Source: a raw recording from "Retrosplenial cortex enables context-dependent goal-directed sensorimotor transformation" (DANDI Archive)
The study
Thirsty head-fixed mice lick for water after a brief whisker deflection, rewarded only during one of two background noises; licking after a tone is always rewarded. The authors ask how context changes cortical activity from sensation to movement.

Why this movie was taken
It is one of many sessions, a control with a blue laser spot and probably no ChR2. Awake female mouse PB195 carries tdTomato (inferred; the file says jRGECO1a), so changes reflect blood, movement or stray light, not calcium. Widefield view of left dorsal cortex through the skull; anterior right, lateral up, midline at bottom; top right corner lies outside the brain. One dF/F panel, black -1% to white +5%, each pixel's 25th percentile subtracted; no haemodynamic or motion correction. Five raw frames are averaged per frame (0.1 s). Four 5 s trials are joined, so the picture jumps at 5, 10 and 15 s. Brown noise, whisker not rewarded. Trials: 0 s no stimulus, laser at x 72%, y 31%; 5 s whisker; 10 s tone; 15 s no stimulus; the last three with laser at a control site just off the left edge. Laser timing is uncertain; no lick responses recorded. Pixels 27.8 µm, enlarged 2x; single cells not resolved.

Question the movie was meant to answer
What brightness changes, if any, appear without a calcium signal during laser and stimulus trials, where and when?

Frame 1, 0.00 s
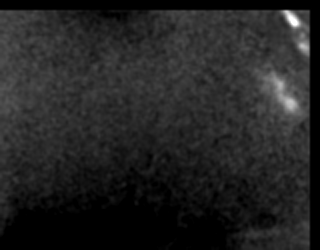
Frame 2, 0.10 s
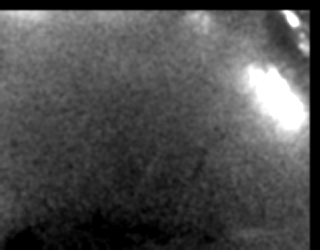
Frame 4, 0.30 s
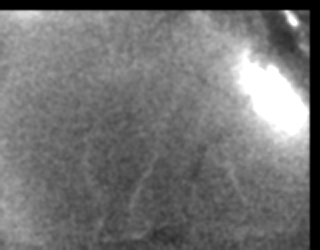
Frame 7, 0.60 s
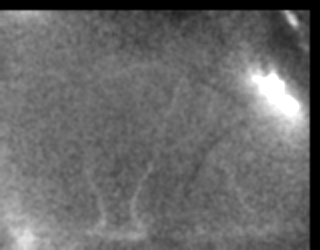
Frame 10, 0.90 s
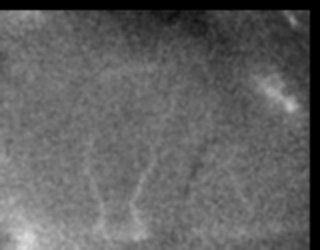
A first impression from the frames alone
Every trial opens dim and then brightens, with a vein turning pale, whatever the stimulus. Seen: cortex is dim at or just after each trial start (0.00, 5.00, 10.20-10.30, 15.00-15.30 s) and brighter by about 0.6, 6.2, 10.8 and 16.1 s. At least one vein toward the midline is paler than its flanks by then. This happens with whisker, tone and no stimulus. The notes treat these swings as ongoing, but four out of four in the same direction suggests they may be locked to the trial. Known: less blood absorbs less tdTomato light, and arousal or body movement can change venous volume. Inference: the mouse may anticipate the trial, or react to something all four trials share, such as the laser light or an enforced quiet period. A trial-locked blood signal like this could imitate a fast cortical response in uncorrected calcium data. Latencies range from about 0.3 to 1.1 s and there are only four trials, so chance is possible.

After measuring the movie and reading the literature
Four trials open dim, but controls don't repeat
In four of four consecutive trials of one mouse the cortex brightens by about 0.3-1.2% within roughly a second of the clip's start, with surface veins brightening in 11 of 12 vein-trial pairs, most likely from a change in blood rather than nerve activity, but the twelve trials in three other control recordings do not show it (6 of 12 rise, as chance gives), so it is not shown to be a general response to the start of a trial.

What could not be tested comes first: there is no pupil or body video, no reflectance channel and no reliable event time here, and only four trials of the session, so the cause is untested. The tests that could be run for a general trial-start response, in other clips, came out against it.

The observation itself is real. The mouse carries a red protein that does not report calcium. Central cortex rises in 4 of 4 trials, by 1.17, 0.90, 0.87 and 0.29 % dF/F; the fourth is ordinary, matched by 24% of later windows. Vein contrast rises in 11 of 12 vein-trial pairs using a mask made outside the openings; one anterior vein falls in trial 2, six pairs are ordinary for later windows, and in trial 4 two of three veins never become paler than their flanks. The change across veins is symmetric in trials 2-4, as a blood change gives, but only 73% symmetric in trial 1, where movement contributes. Light outside the brain does not follow.

Processing cannot make the rise: the baseline is one constant per pixel for the whole clip, five-frame averaging only smooths within 0.1 s, and joins lie between trials, not within the measured windows. Joining does create the jumps that make openings conspicuous, and choosing four trials out of about 359 bursts (89,749 frames at 250 each; inference) may have produced the apparent regularity.

Within this clip the alignment beats random offsets (P=0.005 cortex, 0.001 veins after offset choice; P=0.003 without trial 1), and random sets of four windows from the same mouse's continuous clip match it with P=0.004. These count against chance, though the pattern was picked after viewing. Against locking, only 6 of 12 trials in three other controls open with a rise (P=0.18), where half the effect would be detected (P=0.0008). In the same mouse, cortex gives 3 of 4 (P=0.21) and veins P=0.48, although the full and half effects would be detected; a half-sized cortical effect is not excluded.

The best explanation is ongoing vascular fluctuation linked to arousal or movement that fell in step with four openings (about 55%). A session-limited response to trial or recording start remains possible (about 32%).

The paper's text does not describe an opening rise; its averaged tdTomato figure was not viewable. The nearest paper I opened, PMC12119086, already shows vessel-linked rises of about 1% in a calcium-free protein; PMC4922613 shows global pupil-linked fluctuations in mice, and PMC9049970 trial-entrained responses in humans. Only locking in mice would be new, and it is not established. Averaging all trials with true event times, pupil and video would decide.

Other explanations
1. Real vascular response to trial or recording start, limited to this session or mouse state (about 32%). For: the tests listed against chance above; no-stimulus, whisker and tone trials alike; weak same-mouse hints (cortex 3 of 4; vein offset 0.7 s P=0.047). Against: 6 of 12 in the pooled controls; same-mouse veins P=0.48 although the full and half effect would be detected; half-rise varies 0.2-0.7 s; trial 1 is changing in its first frames, too early for a vascular response to an event at 0 s (established knowledge).
2. Movement alone (about 8%). For: trial 1 vein profile only 73% symmetric, edge changes in trials 1, 3 and 4. Against: symmetric profiles in trials 2-4. Whole-image displacement could not be measured: registration of the dF/F images failed and raw images are not available.
3. Lamp or camera start-up, or laser light directly (about 5%). For: exact 250-frame spacing suggests burst recording (record; inference); laser timing uncertain. Against: outside-brain light does not follow, different rise maps, no clear laser spot, no repeat in the other clips with lasers. A mouse reacting to light falls under rival 1.
4. Baseline subtraction, averaging or joining: see full report; excluded for the rise itself.

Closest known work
Nearest: PMC12119086 (opened): GFP fluorescence in mouse cortex, two-photon and widefield, rises about 1% (two-photon value) at locomotion onset, changes with stimuli, and correlates inversely with vessel size. Same: calcium-free marker, similar size, vessel-linked. Differs: GFP, events identified by behaviour, no lick task. What is left as new: only possible locking to trial or recording start, which this session hints at and the controls do not show.
PMC4922613 (opened): large global haemodynamic component in awake mouse cortex, independent of stimulus, correlated with pupil. Differs: reflectance, visual stimuli.
PMC9049970 (opened): human visual cortex BOLD entrained to trial timing without stimulus, linked to arousal; cites monkey work of Sirotin and Das 2009. PMC6493772 (abstract only): task-related haemodynamic response in monkey V1. Same: stimulus-independent, trial-locked. Differs: species, method; locking is not established here.
PMC8802326 (opened): fidgeting and arousal are prime drivers of spontaneous haemodynamic signals in awake animals.

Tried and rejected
Lamp ramp: outside-brain light does not follow. Laser-spot detection to fix event timing: none clear here, and control-movie spots unclear too, although the method found the jRGECO1a spot. Alignment to the listed 1.0 s event in other clips: no rise. Shared-offset search: nothing significant in pooled controls. No-lick trials only (5): opening 0.05, P=0.45; at 1.0 s -0.17, P=0.79. First vein mask was biased toward paling veins; replaced in a check, which lowered 12 of 12 to 11 of 12. Whole-image registration on dF/F gave meaningless shifts and is discarded. Automatic vein masks in mouse PB198 are poor, so its vein result carries little weight. A 1.7-1.9 Hz midline flicker was noted, not pursued.

